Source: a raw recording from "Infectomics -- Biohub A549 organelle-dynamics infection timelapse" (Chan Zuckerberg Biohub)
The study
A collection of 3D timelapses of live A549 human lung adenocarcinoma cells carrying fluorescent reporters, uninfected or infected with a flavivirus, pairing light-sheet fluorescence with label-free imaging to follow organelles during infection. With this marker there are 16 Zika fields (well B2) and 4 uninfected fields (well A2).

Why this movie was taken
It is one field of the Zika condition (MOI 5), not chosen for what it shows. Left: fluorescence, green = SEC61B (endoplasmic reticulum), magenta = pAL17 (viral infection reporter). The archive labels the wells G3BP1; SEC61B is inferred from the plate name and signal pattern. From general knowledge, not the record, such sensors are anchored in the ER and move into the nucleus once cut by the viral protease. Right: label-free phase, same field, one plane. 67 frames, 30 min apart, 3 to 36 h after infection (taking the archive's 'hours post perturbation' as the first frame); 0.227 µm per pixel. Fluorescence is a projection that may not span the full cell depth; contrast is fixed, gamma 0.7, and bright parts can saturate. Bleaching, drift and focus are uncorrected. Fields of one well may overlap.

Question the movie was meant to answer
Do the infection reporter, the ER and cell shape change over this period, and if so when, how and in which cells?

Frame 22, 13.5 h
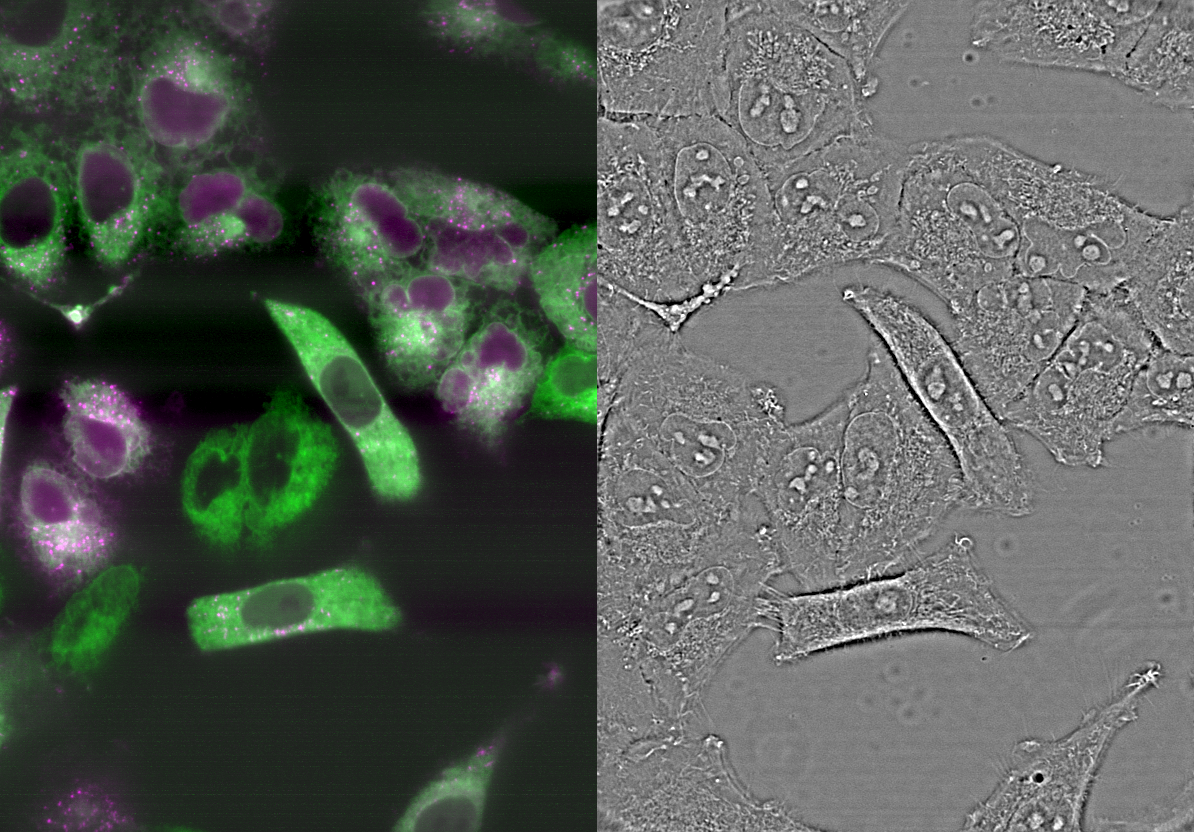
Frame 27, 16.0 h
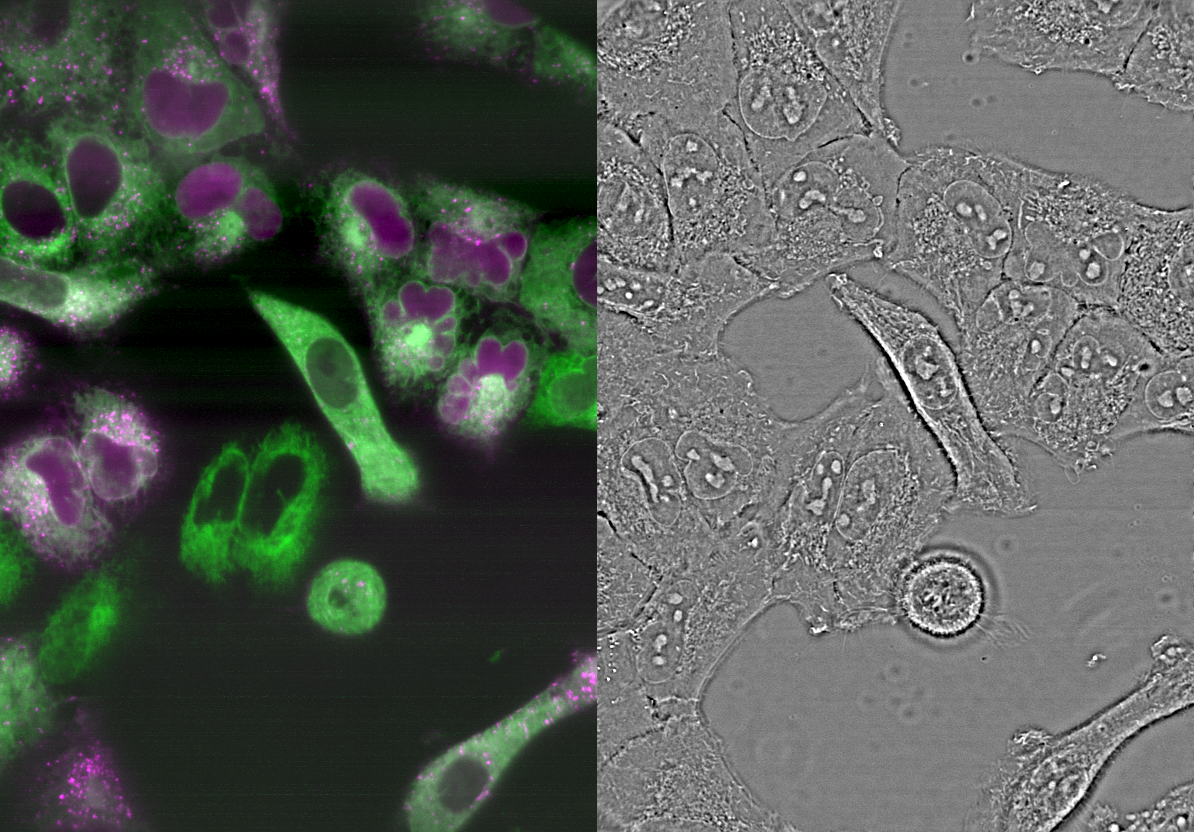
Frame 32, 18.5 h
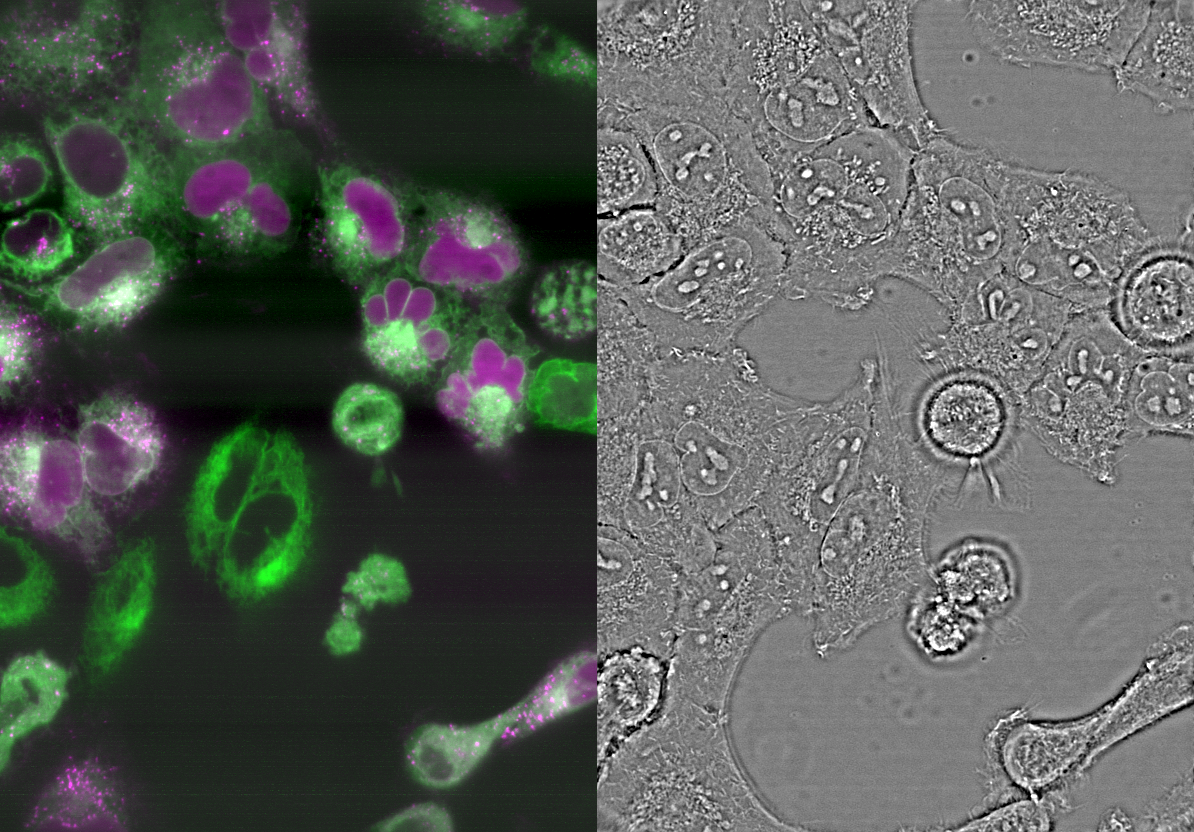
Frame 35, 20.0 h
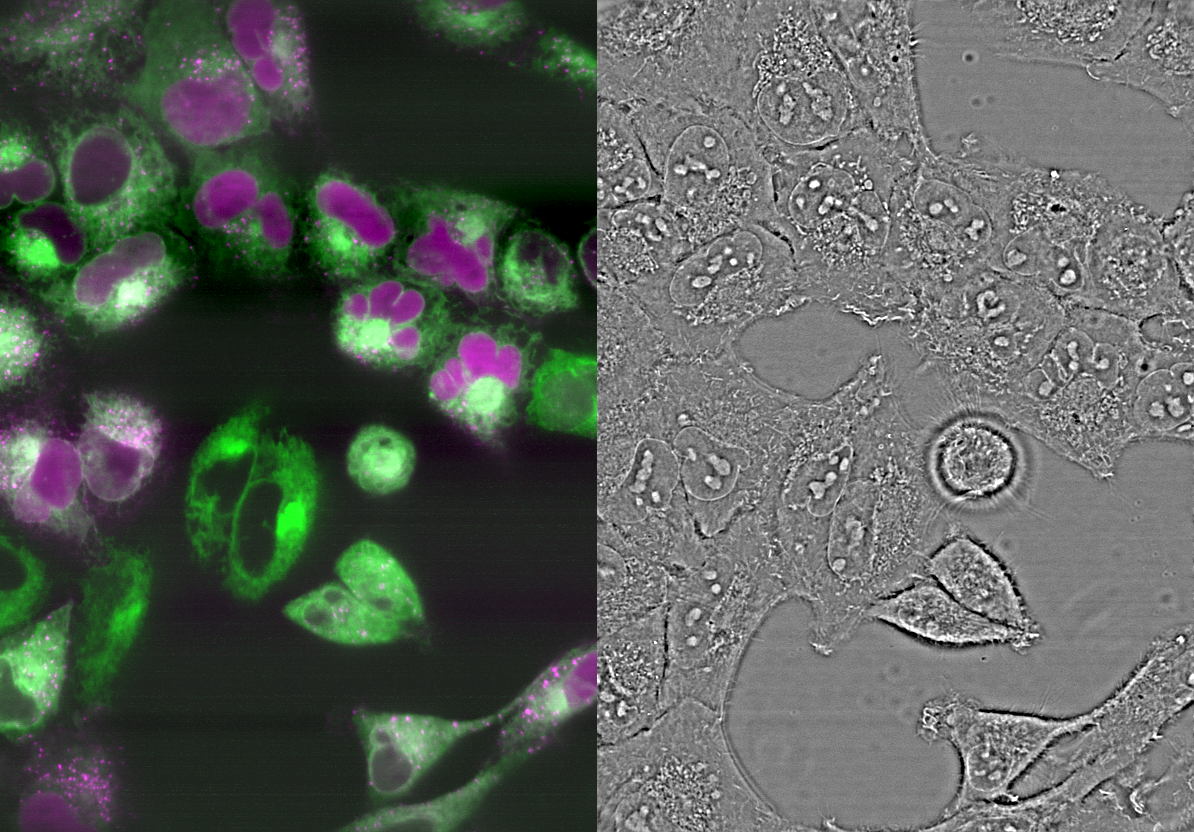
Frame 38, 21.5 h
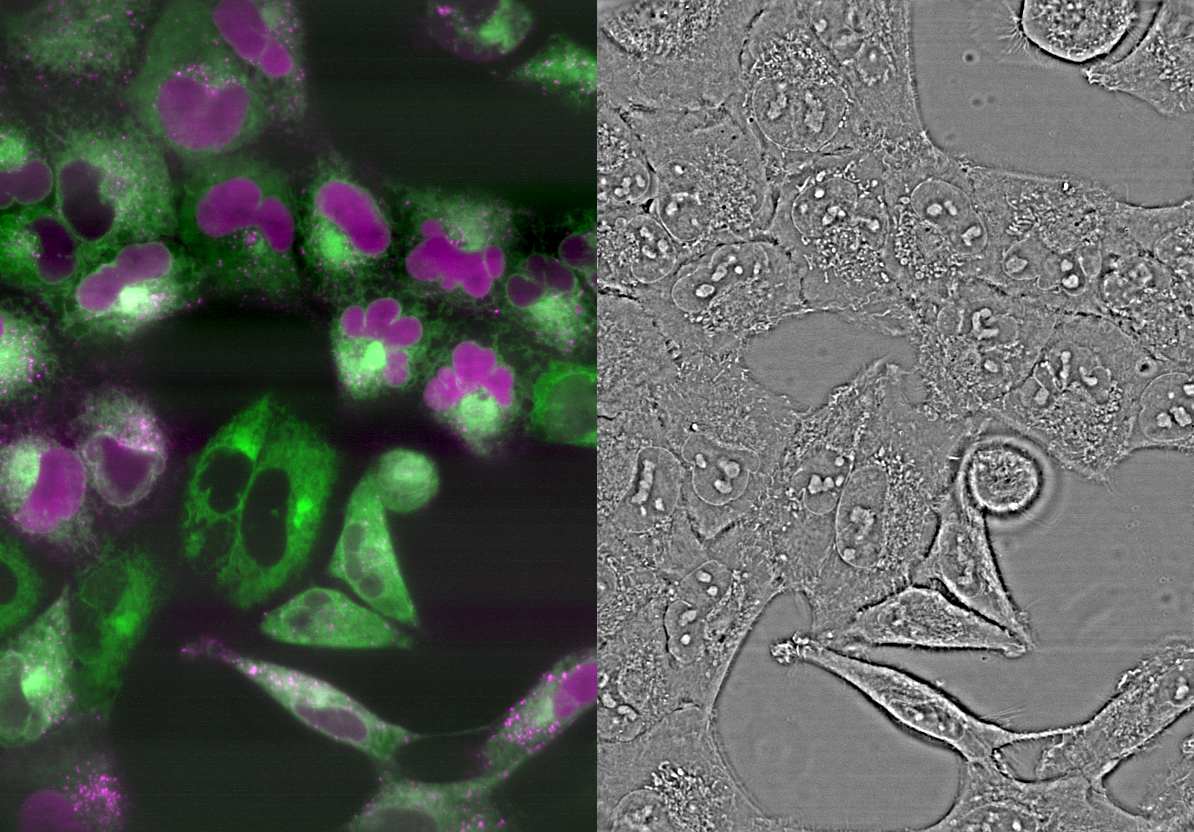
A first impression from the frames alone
Persistence of the juxtanuclear ER focus goes with the later course of nuclear reporter. Seen: the double-lobed cell loses its compact ER patch from about 17 h, and its nuclear reporter peaks near 20 h, then dims as the nucleus becomes broad and pale. The kidney-nucleus cell never shows a tight ER ball, only a loose hollow, and also peaks and dims. The rod-nucleus cell, the petal daughters and the brightening reporter-rich neighbour keep an ER mass and stay bright or brighten to 30-36 h. Inference: a lasting ER focus may mark continuing protease output, and its loss may mark controlled or stalled infection. Alternatively, flattening spreads both ER and nucleus thinner and lowers both signals together. The cells are few and were picked after the fact.

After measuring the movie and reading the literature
Lost ER focus, stalled infection signal: mixed evidence
In one field of Zika-infected cells, five cells that kept a compact clump of endoplasmic reticulum beside the nucleus gained nuclear infection signal while three that lost it gained little or none after 24 h, but this link failed in 20 cells of three other fields, and only a narrower hint survives: six cells gained less signal than is typical just after their clump broke up.

The main test went against the idea. In twenty cells from three other Zika fields, ER focus contrast did not track later change in nuclear reporter (rho -0.09, interval -0.52 to 0.38). Twelve cells without a focus rose as much as eight with one. Absolute perinuclear ER brightness did correlate with integrated change there (0.52), but not with mean change.

In the main field the pattern is real but was chosen after the fact. Zika gathers endoplasmic reticulum into a mass beside the nucleus; the magenta sensor is presumed to enter the nucleus once cut by the viral protease. The double-lobed cell's patch breaks up by 17 h into a smooth haze, and phase shows the cell intact. The kidney cell, contrary to the first description, does have a notch-side patch, lost by 16 h. Five of five focus-keepers gained integrated reporter from 24 to 33 h (x1.05 to 1.69); three of three cells without one gained little or lost (x0.82 to 1.04).

Two corrections matter. The double-lobed cell's dimming is largely geometry: median falls 28% while the nucleus broadens 35-40% and the total is roughly level until 33 h. The kidney cell, at constant area, does lose 23%. And an omitted multi-lobed neighbour loses most of its focus at 22-24 h, yet its total rises until 30 h.

A narrower lead survives. I found six cells, in three fields, whose focus dispersed. In six of six, reporter gain over the next 3-4 h was below the median of non-dispersing cells at the same frames. Three were flat or falling; three still rose. The events were picked by eye, early controls number four, neighbours are not independent, and one focus-keeper, petal B, also levels off. I put this at about 30%.

What is seen is dispersal and weaker gain. Protease output, stalled infection and cause are untested: a plateau could mean the uncut sensor ran out. The projection may not span the cell, so flattening or movement in depth could lower both signals; bleaching or drift adds to the late falls.

No paper accompanies the record. The nearest opened work links nuclear reporter with perinuclear ER intensity in dengue (PMC9640912); ER convergence into main compartments is known for Zika (PMC10754076). Break-up of an established focus with a weaker reporter gain was not found in the searches made. Deciding it needs 3D stacks, total sensor, unselected cells and replication staining.

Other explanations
(a) Flattening lowers mean brightness. Fits 1 of the 2 named dimming cells (double-lobed: area up 35-40%, median -28%, total about level to 33 h). Fails for the kidney cell. About 50% as a contributor.
(b) Uncut sensor runs out, or host protein synthesis falls, so the nucleus plateaus whatever the protease does. Fits the levelling curves. Untested; about 45% as a contributor.
(c) A lasting focus is an active replication compartment and its loss means stalled infection (the reader's idea). Fits 8 of 8 main cells as a ranking and 6 of 6 event comparisons in direction; contradicted by the 20-cell test and by 3 of 6 cells still rising. About 20%.
(d) Bleaching or illumination drift. A shared bump at about 28 h and late falls in most main cells (rod 1687 to 1471; multi-lobed 1960 to 1505) show that it contributes. It cannot explain time-matched differences. About 10% as main cause.
(e) Segmentation and neighbour contamination: kidney ring after frame 49, incomplete masks before frame 29. Affects the kidney event value most. About 10%.
(f) Projection. It may not span the cell, and its type is unknown. A cell that flattens or moves in depth could lose both its ER focus and nuclear brightness without biological change; 'integrated' is therefore a proxy. About 25% as a contributor.

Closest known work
Nearest: PMC9640912 (opened, passages). ER-anchored, protease-released nuclear reporter plus ER marker in live DENV-infected U2OS cells; nuclear reporter rises from about 8 h and correlates positively with perinuclear ER intensity. Same: reporter principle and single-cell ER-reporter link. Differs: DENV, 20 h of imaging, ER intensity rather than focus persistence; no dispersal in the passages read.
PMC10754076 (opened, passages): ZIKV gathers ER into perinuclear main replication compartments in step with viral RNA from 16 h; small clusters disappear as the main one forms. Differs: no loss of the main compartment in the passages read.
PMC13517270 (opened, passages): NS3 alone can build a juxtanuclear ER-recruiting compartment; fixed cells, no lifetimes in the passages read.
PMC7708840 (abstract only): dense central ER matrices in ZIKV infection.
Left as possibly new: break-up of an established focus in a living cell, and a weaker reporter gain after it.

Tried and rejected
- Per-frame segmentation split lobed nuclei; replaced by marker propagation.
- First focus contrast included empty background; recomputed with a narrower ring and cell-only median.
- Field overlap by cross-correlation gave only weak matches on small overlaps (0.64-0.72); none established, though all Zika fields share a well.
- First event-aligned script returned nothing; rerun, then given time-matched controls.
- Display saturation and repeated frames: rejected.
- Late ER dimming confined to the losers: rejected, since perinuclear ER falls in most tracked cells after 24 h.
- Growing nuclear area as the explanation for other4 c12: not supported, area change is like controls.

